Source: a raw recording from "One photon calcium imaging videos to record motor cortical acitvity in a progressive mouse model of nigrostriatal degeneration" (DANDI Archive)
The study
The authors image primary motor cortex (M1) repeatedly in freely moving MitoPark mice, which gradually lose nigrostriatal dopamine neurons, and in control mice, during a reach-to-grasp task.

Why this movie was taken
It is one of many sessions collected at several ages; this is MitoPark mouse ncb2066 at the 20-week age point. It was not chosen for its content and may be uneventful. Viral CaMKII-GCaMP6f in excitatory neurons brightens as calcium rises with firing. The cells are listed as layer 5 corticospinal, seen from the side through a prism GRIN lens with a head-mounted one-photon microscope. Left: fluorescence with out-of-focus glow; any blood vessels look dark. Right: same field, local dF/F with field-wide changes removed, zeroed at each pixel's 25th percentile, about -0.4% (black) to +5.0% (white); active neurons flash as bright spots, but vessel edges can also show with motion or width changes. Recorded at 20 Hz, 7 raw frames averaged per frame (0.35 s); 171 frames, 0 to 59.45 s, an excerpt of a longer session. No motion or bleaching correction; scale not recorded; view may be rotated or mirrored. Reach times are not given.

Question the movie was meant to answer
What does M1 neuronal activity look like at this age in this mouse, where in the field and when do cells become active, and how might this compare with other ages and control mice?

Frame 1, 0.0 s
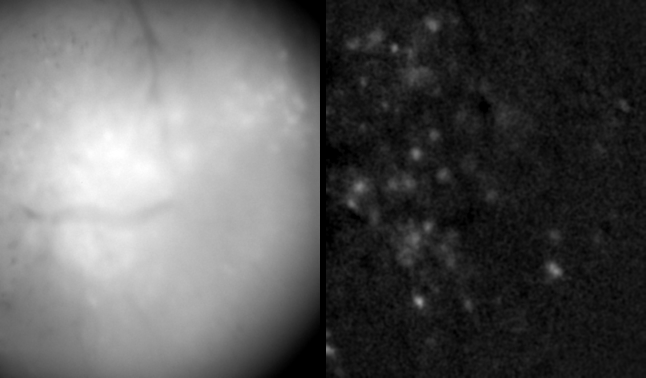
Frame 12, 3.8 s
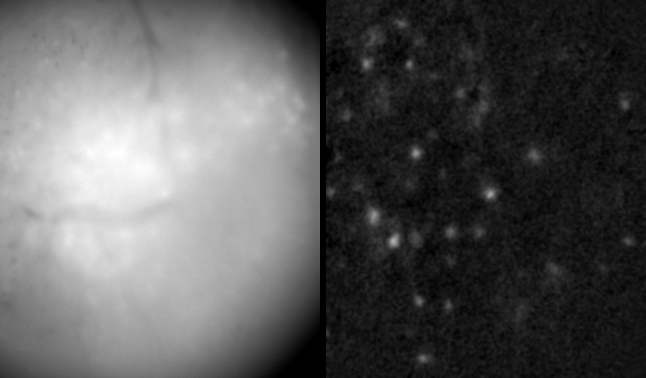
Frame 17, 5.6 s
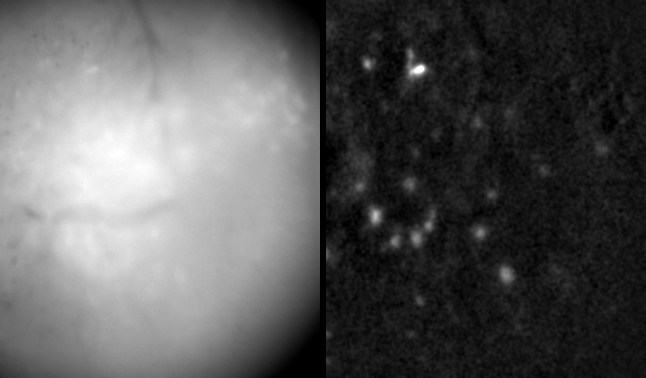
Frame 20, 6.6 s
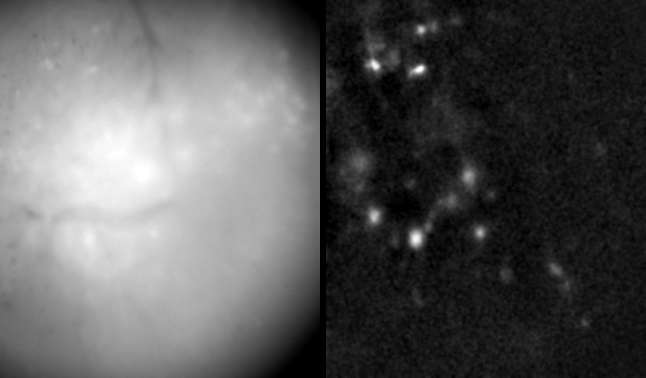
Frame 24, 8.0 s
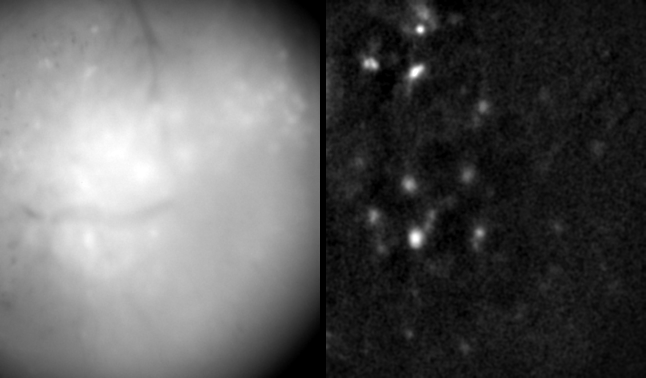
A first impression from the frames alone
One spot at the vessel's end goes both below baseline and above it, so the 'cell' there may be partly vascular. Seen: a dark spot sits at the vessel's end at 0-3.1 s and 42.3-45.1 s, and faintly at 59.5 s. At essentially the same position a bright spot, described in the notes as a neuron, appears at about 10-20 s, 33-35 s, 47.6 s and 54.2 s. At 54.2 s a bright line along the vessel runs into it. Inference: slow dilation and constriction of a vessel segment could make one place alternately dark and bright. Alternatively, a real neuron is active so often that its 25th-percentile baseline is raised and silence looks dark, or a neuron and a vessel overlap. The notes treat the dark spot as vascular and the bright spot as a cell without noting that they coincide.

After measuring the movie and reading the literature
A busy neuron looks dark when it rests
A spot at the end of a blood vessel that turns both dark and bright is best explained as one very active neuron lying over the vessel, whose rare quiet moments look black because the display takes its zero level from moments when the cell was still partly active.

What could not be tested comes first. There is no 20 Hz trace and no reference channel, so a small vascular share of this one spot's signal is not excluded.

The observation holds: at the end of the descending vessel the same place is black at 0-3 s and about 42-45 s and white in between and later, with footprint centres within about 0.4 px. The proposal that slow vessel swings cause this does not fit. The fluorescence trace rests on a floor that returns to within 0.07% after 40 s, rises in steep steps and decays over seconds. Its steepest rise is 2.47 times its steepest fall and its skew is 1.15; no vessel measure exceeds 1.45 or 0.19, although the ratio alone overlaps between cells (1.13-2.30) and vessels. Over 21 isolated rises averaging 0.76%, vessel depth at y 45-75 changed by at most 0.02% in the following two seconds.

The blackness comes from the display. Each pixel is zeroed at its 25th percentile over this 60 s excerpt, and this cell is near its floor in only 12-18% of frames. A longer excerpt or lower percentile could remove the black spot. The bright transients are in the unsubtracted panel; averaging seven raw frames blurs their rise but could not create them.

Several measurements speak against a purely neuronal account. Level with its whole surround when dark (862.8 against 863.3), the spot lies about 0.8-0.9% below it once vessel pixels are excluded, consistent with a steady vessel shadow. Weak correlations with the vessel exceed a circular-shift null: -0.27 frame to frame and -0.23 with width nearby, +0.38 farther up. Their opposite signs do not suit one widening vessel, and blur from the cell or slight motion may explain them. The line at 54 s is also unresolved: a shift alone predicts too little.

In six movies 8 of 382 spots go black for at least 15 frames; 7 of 8 rise steeply like neurons, and one, beside a dark structure in the control, looks vascular. Black-then-bright neuron-like spots thus occur in the control too, in 3 of 5 other movies. But only 5 of 8 have a quiet fraction below 0.3, so the percentile account is shown for this spot, not for all.

The passages read of the source preprint do not discuss it. The nearest opened paper shows that silencing reveals active neurons' true baseline; baseline choice and vessel effects on fluorescence are known as well. The result is a display artefact of a busy neuron over a vessel, at about 88%.

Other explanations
(1) Vessel width change alone (about 2%): predicts smooth symmetric swings and vessel changes locked to the spot. Against: kinetics, footprint, 21-event average. A planted 2% depth change locked to the spot altered far-vessel r from 0.38 to 0.52 and frame-to-frame r from 0.22 to 0.35, so the test responds to small changes, though from a non-zero start. (2) Neuron with a small real vascular modulation (about 7%; not excluded). For: weak couplings above; steady shadow; line at 54 s. Against: opposite signs in near and far vessel, small size; cell blur and 0.1-0.3 px motion could also give them. (3) Motion alone (about 1%): shift range 0.36/0.74 px, while 0.3 px sideways predicts about 0.001% at the spot; out-of-plane motion is not measured. (4) Two overlapping sources, one dark and one bright (about 2%): centres agree within 0.4 px; a nearby separate cell sits at (151,121). The line at about 54 s exists, up to 0.64% some 3 px right of the vessel axis; simple shift predicts at most 0.16%. Vessel narrowing, a dendrite, cell blur and axial motion were not separated. Over the clip the line signal does not follow the spot (r -0.11); its r -0.92 with vessel depth is partly because both measure the same dip.

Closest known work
PMC11017743 (opened), nearest: lidocaine silences spontaneously active sensory neurons and reveals their true GCaMP6s baseline. Same: ongoing activity hides resting fluorescence. Differs: ganglion, drug, no vessel. PMC8032960 (opened): choice of F0 alters measured events; passages read show no cell like this at a vessel. PMC12119086 (opened): vessel dilation and constriction change apparent fluorescence of nearby cells; the basis of the vascular rival, with activity-independent GFP. PMC5871355 (opened): CNMF-E treats vessel hemodynamics as background and cells as decaying transients on a constant baseline. PMC13252005 (opened): source paper. Left as new: only this particular spot's diagnosis; no new biology.

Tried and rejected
Withdrawn after the recheck: that the spot is 'never darker than its surroundings' (fails when vessel pixels are excluded); that the two control cells lie off any obvious vessel (darkest local contrast within 12 px is -3.37% and -1.69%, against -3.52% here, and bright cells also make such dips); that vessel measures hardly relate to the spot at all. Rejected: motion as the whole cause. Lagged vessel correlations to +/-3.5 s stay within |r| 0.28 for depth, width, area and centre. A faint streak up-left of the spot could be a dendrite (0.06-0.11 against MAD 0.02-0.03); not claimed. The same cell at 16 weeks was not identified; the nearest variability peak was weak and at the edge of the search box. By skew alone this spot ranks 34 of 59 in its movie; its below-zero gap ranks 1 of 59 (0.91%). A check stopped on a printing error after its results; the rest was rerun in a check.

